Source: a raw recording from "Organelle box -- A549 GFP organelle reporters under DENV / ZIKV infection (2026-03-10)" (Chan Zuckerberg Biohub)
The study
Live A549 human lung adenocarcinoma cells, each well carrying one GFP-tagged organelle marker, were imaged in 3D on a spinning-disk confocal in two uninfected wells, a dengue-infected well and a Zika-infected well per marker.

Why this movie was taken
It is one of 16 fields from dengue well C3, part of a systematic collection and not chosen for what it shows; fields of one well may overlap and are not independent replicates. Left panel: GFP-tagged ACTB, a marker for the actin cytoskeleton, as a maximum projection that may not span the whole cell depth (gamma 0.7, fixed contrast, brightest parts can saturate). Right panel: the same field in label-free phase, one plane, reconstructed from brightfield. There are only 4 frames, at 0, 6, 12 and 18 h after the first; filming began a few hours after virus was added, dose not given. Scale 0.353 µm per pixel. No channel reports which cells are infected. Cells can move, divide or detach unseen between frames. Bleaching, drift and focus are uncorrected.

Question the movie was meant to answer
Do the actin reporter, cell shape and cell number change over 18 h in a dengue-exposed well, and does any change differ from the uninfected wells?

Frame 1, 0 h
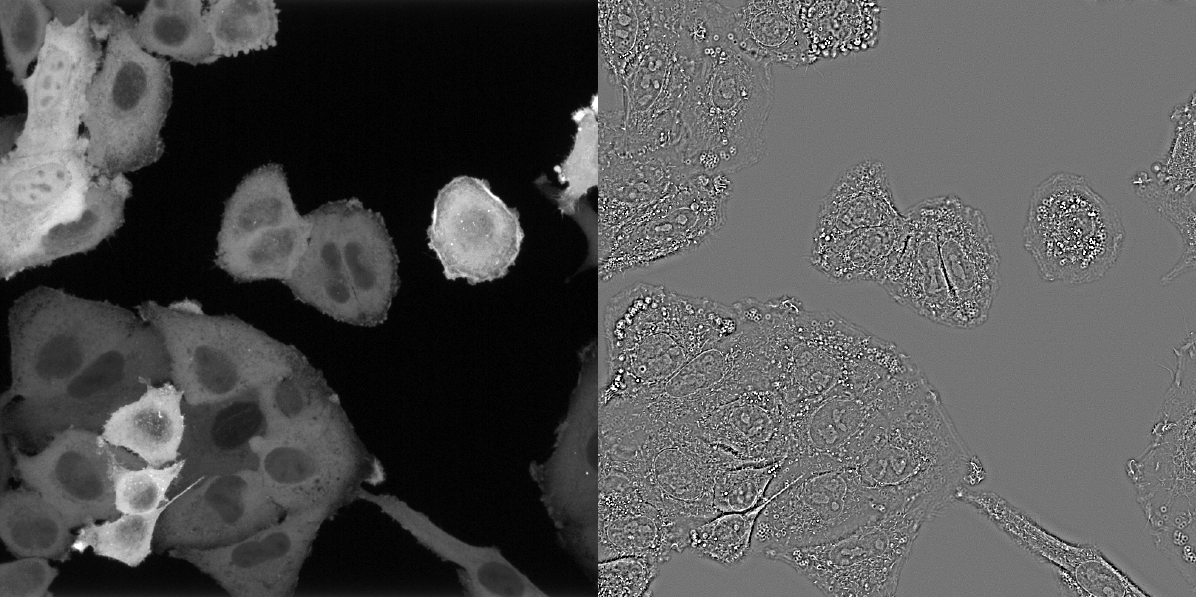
These are A549 lung epithelial cells, which grow as attached islands and use actin to spread, hold their neighbours and crawl. Actin cycles between soluble monomers and filaments, which form the cortex, the protrusions at free edges and the contractile bundles. GFP-ACTB reports both pools, so the smooth cytoplasmic signal here probably includes much unpolymerised actin, while the brighter rims and spiky edges mark filament-rich cortex and small protrusions. Most nuclei are dimmer than the cytoplasm, consistent with the known active export of actin from the nucleus; fine lines crossing one dim nucleus are probably filament bundles above or below it.

Dengue is known to enter by endocytosis and replicate on ER membranes over many hours, so the experiment asks whether that burden alters actin, shape or survival.

At this point the cells look well attached. Phase shows intact nuclei with nucleoli, granular cytoplasm and broad, thin margins around a large island, smaller groups and a solitary, roundly spread cell with a bright actin rim. Reporter level differs greatly between neighbours, probably from unequal expression, though the compact bright cells in the island may also be thicker. Brightness therefore cannot identify infected cells, and none can be recognised here.

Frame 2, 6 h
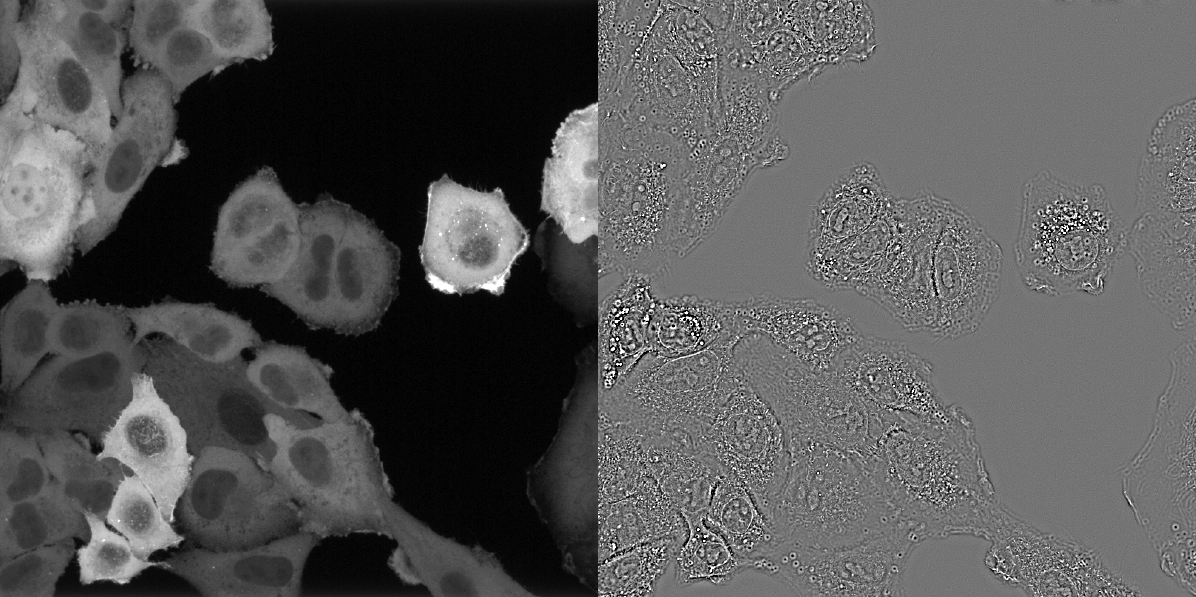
The solitary cell has reorganised its cortex from a nearly continuous actin rim into a polarised one. Two GFP-ACTB-rich ruffles now occupy one side, while the other margins are straight or slightly concave between corners, with fine spikes. Rac-driven branched assembly probably builds the ruffles, as in other crawling cells, while actomyosin tension pulls the edges taut between adhesions. The spikes could be filopodia or retraction fibres. Its nucleus now lies toward the ruffled side, but the cell has barely travelled. GFP-ACTB puncta, already present at 0 h, are more conspicuous beside the nucleus; they could be vesicle-associated actin or reporter aggregates.

The large island has rearranged, with cells along its free edge shifting and reshaping while contacts persist. The neighbouring cluster keeps its closely paired nuclei and spreads slightly.

Phase still shows attached cells with intact nuclei and no obvious death. This is ordinary epithelial motility as far as one can tell; nothing here assigns it to dengue without the uninfected wells.

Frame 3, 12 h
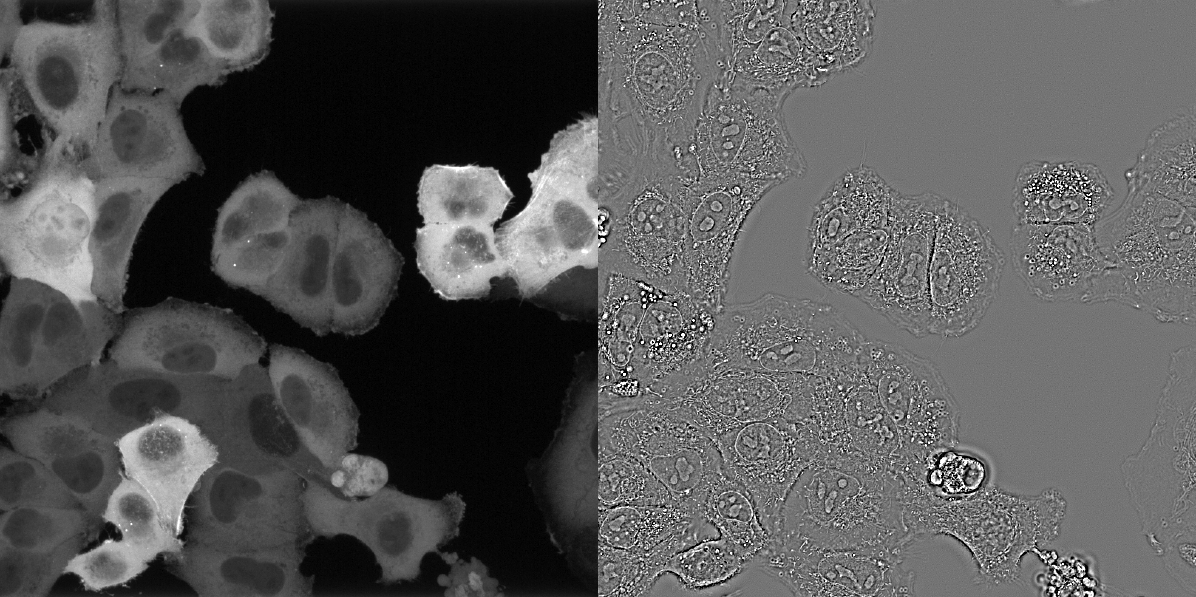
The solitary cell has probably divided. Two smaller cells now occupy its place and meet along a straight shared boundary, one with a two-lobed nucleus and the other with a single irregular one, though mitosis and cytokinesis fell between frames. The bright neighbour has spread across and touched them, so they are no longer isolated.

Death now appears alongside growth. At the lower island's free edge sits a compact, lobed, refractile body that still contains GFP-ACTB. The spread cell that held this edge at 6 h is gone and had a similar reporter level, so it is the likely source. A granular, blebbed remnant lies nearby and may have drifted in. Both resemble apoptotic cells, in which ROCK1-driven actomyosin contraction is known to cause blebbing (PMC8087448); the lobes argue against simple mitotic rounding. Dengue could contribute, but so could ordinary turnover or imaging stress.

The two islands have joined more broadly at their edges. A cell spanning them has a smooth concave margin, probably actomyosin tension between adhesions. The right-hand pair in the small cluster keeps the boundary it has had since 0 h, so these are separate, stably joined cells. Most cells keep their cortex and spread shape, so there is no general actin collapse.

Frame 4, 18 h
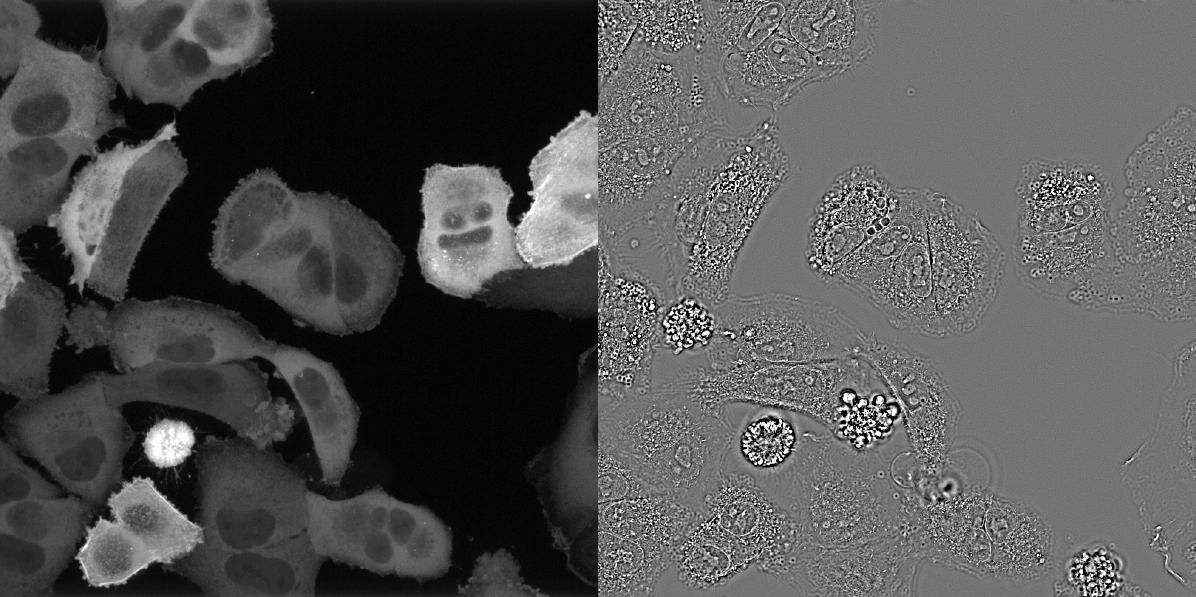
The lower island is losing cells and cohesion. Its bright upper cell, spread at 12 h, is now a compact ball about 18 µm across on sparse retraction fibres. It is probably dying: dividing cells in the uninfected wells are smooth, with dense fibres and sometimes a chromosome plate, whereas this one is knobby and coarse. Rounding thickens a cell, so its brightness need not mean more actin. Two blebbed bodies lie near where GFP-poor cells had nuclei at 12 h, so their low GFP probably preceded death. The earlier refractile body is now a ballooned ghost with about tenfold less GFP, fitting membrane rupture.

In the small cluster, one cell of the left pair has filled with coarse granules and a few vacuoles, and its central GFP has roughly halved, probably an injury response.

Survivors stretch into narrow bridges with concave edges, probably under actomyosin tension. Growth continues too: a cell with one nucleus beside the lower island has probably divided, since two cells with a sharp boundary now occupy its place. The solitary cell's supposed daughters have lost their straight boundary, though their nuclei and granules stay in two groups; cytokinesis may have failed, or the cells may overlap. Late dengue injury fits the rising death, but no marker shows which cells are infected.

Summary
A549 cells spread, adhere and crawl by cycling actin between monomers and filaments; GFP-ACTB reports both pools. At 0 h, well-attached islands showed soluble-looking cytoplasmic signal with filament-rich rims and spikes. By 6 h, a solitary cell had replaced its nearly continuous rim with ruffles on one side and taut edges elsewhere, while island cells rearranged without losing all contact. At 12 h, that cell's place held two apparent cells with a shared boundary, probably after an unseen division, and the islands had joined more broadly. The first obvious dying cells, compact or blebbed, also appeared at 12 h. By 18 h, a bright ball tethered by retraction fibres had replaced one spread cell. Blebbed, GFP-poor bodies and a ruptured-looking ghost lay among or beside the lower island's survivors, some of which had stretched into narrow bridges. The small cluster stayed cohesive, but one of its cells had filled with granules and vacuoles. Another cell beside the lower island had probably divided. Survivors kept actin-rich edges, so death was local and actin did not collapse generally.

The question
Partly. Cell shape and actin organisation change: the solitary cell's rim polarises between 0 and 6 h, and the lower island opens gaps with rounded and blebbed cells between 12 and 18 h. Attached cells are lost there, but net cell number is unclear because two divisions are probable, cells overlap and others cross the field edges. The area covered by GFP-positive cells rises from about 51% to 62% by 12 h, then falls to 58%, and total reporter signal falls by about 20% over that last interval; expression, thickness and bleaching prevent reading this as actin content.

Compared with four fields from the two uninfected wells, ruffling, concave edges, motility and division look ordinary. Late death looks different: those fields show smooth mitotic cells but no clear blebbed corpses or vacuole-filled cells at 18 h, and their covered area is still rising between 12 and 18 h, by 4 to 8% of the field. A second dengue field also shows blebbed bodies, vacuolated cells and a plateau in coverage. This fits late dengue injury and makes general imaging stress a less complete explanation, but two fields of one dengue well are not independent replicates and infected cells are unmarked.

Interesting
1. The supposed daughters share one outline at 18 h, with three dark, nucleus-like profiles and no clear boundary. One daughter's nucleus was already two-lobed at 12 h, so three profiles need not mean new fragmentation. Failed cytokinesis, fusion or overlapping cells remain possible. Confidence is low; image every 10 minutes with DNA and membrane labels.

2. Two very bright cells in the upper-left island at 0 h have unusually GFP-rich nuclei with dark nucleolus-like spots. One such cell is followed to 18 h, with a nuclear signal about 0.7 to 0.9 of its cytoplasm from 6 h, against roughly 0.2 to 0.3 in a neighbour. Similar bright cells occur in the uninfected wells, so infection is not needed. Overexpression may exceed export by exportin-6, known to remove nuclear actin (PMC6694222), or GFP may be cleaved; out-of-focus cytoplasm could contribute. Test with single z-planes, GFP blotting and exportin-6 perturbation.

3. Dying cells differ: the tethered ball is GFP-rich, while blebbed bodies are GFP-poor. The blebbed bodies lie where weakly labelled cells had stood and have similar signal, so starting expression probably explains this contrast. The lobed body of 12 h is different: it was GFP-rich, and the ghost in its place holds about tenfold less, as expected if rupture released soluble actin. Confidence is moderate. Track cells frequently with caspase and membrane-integrity dyes.

4. Granular or vacuolated cells appear late in both dengue fields examined. Dengue is known to trigger ER stress in A549 cells (PMC2045667), so swollen ER is one guess, lysosomes another. Confidence in the cause is low; stain for dengue antigen, ER and lysosomes in infected and control wells.

